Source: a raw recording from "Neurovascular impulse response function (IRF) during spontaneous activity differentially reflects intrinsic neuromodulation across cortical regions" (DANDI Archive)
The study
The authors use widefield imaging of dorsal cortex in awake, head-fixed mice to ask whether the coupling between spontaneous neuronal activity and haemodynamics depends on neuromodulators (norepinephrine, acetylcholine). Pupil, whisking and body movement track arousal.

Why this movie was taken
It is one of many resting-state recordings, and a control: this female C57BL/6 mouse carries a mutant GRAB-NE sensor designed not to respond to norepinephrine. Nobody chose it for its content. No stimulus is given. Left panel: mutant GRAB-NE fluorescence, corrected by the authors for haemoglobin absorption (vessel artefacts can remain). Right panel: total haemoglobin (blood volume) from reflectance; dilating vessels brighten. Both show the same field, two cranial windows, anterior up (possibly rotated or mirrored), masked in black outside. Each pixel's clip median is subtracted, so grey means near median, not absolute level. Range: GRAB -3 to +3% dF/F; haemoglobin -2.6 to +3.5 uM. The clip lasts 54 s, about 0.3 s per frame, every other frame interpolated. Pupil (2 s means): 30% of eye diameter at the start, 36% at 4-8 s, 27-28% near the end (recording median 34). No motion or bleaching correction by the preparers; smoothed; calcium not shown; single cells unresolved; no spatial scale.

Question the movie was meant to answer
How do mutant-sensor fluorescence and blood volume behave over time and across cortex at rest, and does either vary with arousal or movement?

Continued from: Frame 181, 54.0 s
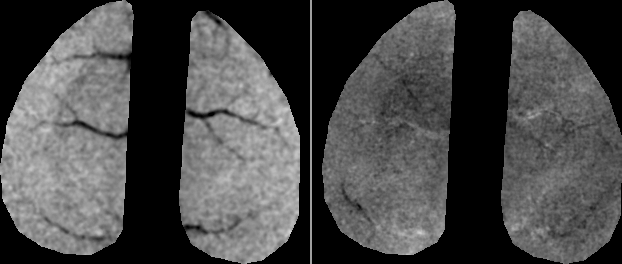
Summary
Pial arteries and the arterioles they supply change calibre under the influence of neuronal activity and neuromodulators, setting the blood volume of the cortex, which then drains to midline veins. In this resting mouse, both hemispheres fill and empty almost together (r = 0.98), irregularly, a few seconds apart, with no dominant rhythm. Blood volume is low at 0 s, peaks near 1.8, 7.8, 10.8, 20.4-21.0, 30.0, 46.2 and 51.0 s, and is depleted by 1-1.7 µM near 9, 13.8, 19.2, 25.2, 32.4 and 37.2 s. Veins sometimes fill about half a second after arteries, most clearly at 20.4-21.0 and 45.6-46.8 s, but not always; some abrupt venous switches probably include movement or pressure changes. Territories diverge: one hemisphere dilates more at 41.4 s, and central-medial cortex keeps its blood at 43-44 s. Mutant-sensor fluorescence opposes blood volume mainly at the lateral margins (r about -0.6) and hardly at all medially. In the large veins it follows tissue filling by 0.6-1.2 s (r = 0.6).

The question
The movie answers this partly. Blood volume and mutant-sensor fluorescence both vary spontaneously across cortex. Their inverse relation is weak overall (r = -0.3) and fails at 22.2-22.8, 31.2-36.0, 40.2-40.8, 49.2-49.8 and 54.0 s. Since this sensor should not report norepinephrine, imperfect haemoglobin correction, oxygenation, autofluorescence or motion are likelier sources. Fluorescence nevertheless relates to behaviour: in 2 s averages it rises with body movement (r = 0.5) and in the 2 s after whisking (r = 0.7), and it is lowest at 49.2-49.8 s while the mouse is still. The same signs appear in three other control recordings, from this mouse and two others, so a movement-linked signal is not proof of norepinephrine; in other mice apparent GFP fluorescence also rises by about 1% at locomotion onset [PMC12119086]. Blood volume tends to be lower in the 2 s after stronger whisking (r = -0.7 here, -0.6 in this mouse's other recording), but this is weak in the other two mice. Neither signal's link to the pupil exceeds what slow trends could give, and the largest blood surges, at 46 and 51 s, occur with a small pupil. These are coarse correlations in short clips and do not show cause.

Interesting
1. Venous fluorescence ignores venous blood volume (r about 0.1) but brightens 0.6-1.2 s after tissue fills and darkens after it empties, as at 45.0-46.8 and 54.0 s. The same lag appears in the other three control recordings. Imperfect correction of venous oxygenation, which should rise after dilation, would explain it. The timing is well supported, the cause moderately. Compare separate oxy- and deoxyhaemoglobin traces after motion correction.

2. A fixed tissue arc, clearest in one hemisphere, dims over depleted cortex (44.1 s) and brightens with refilling (29.7 s). Relative to its neighbours, its fluorescence tracks its own blood volume almost perfectly (r = 0.98, also in another recording of this mouse), and it fills in step with surrounding tissue, only more. This points to local overcorrection of haemoglobin rather than late reperfusion. Why blood volume swings most there is open; an arterial border zone is one guess. Map arterial territories, and repeat in sensor-free mice.

3. Central-medial cortex keeps its blood in both hemispheres at 43-44 s, during a movement bout, yet lags its surroundings at 49.2-49.8 s in a still mouse. Matched limb sensorimotor activity could set its arteriolar tone independently of the global drive. Confidence is moderate for regional control, low for the cause. Align calcium, whisking and body movement with its blood volume.

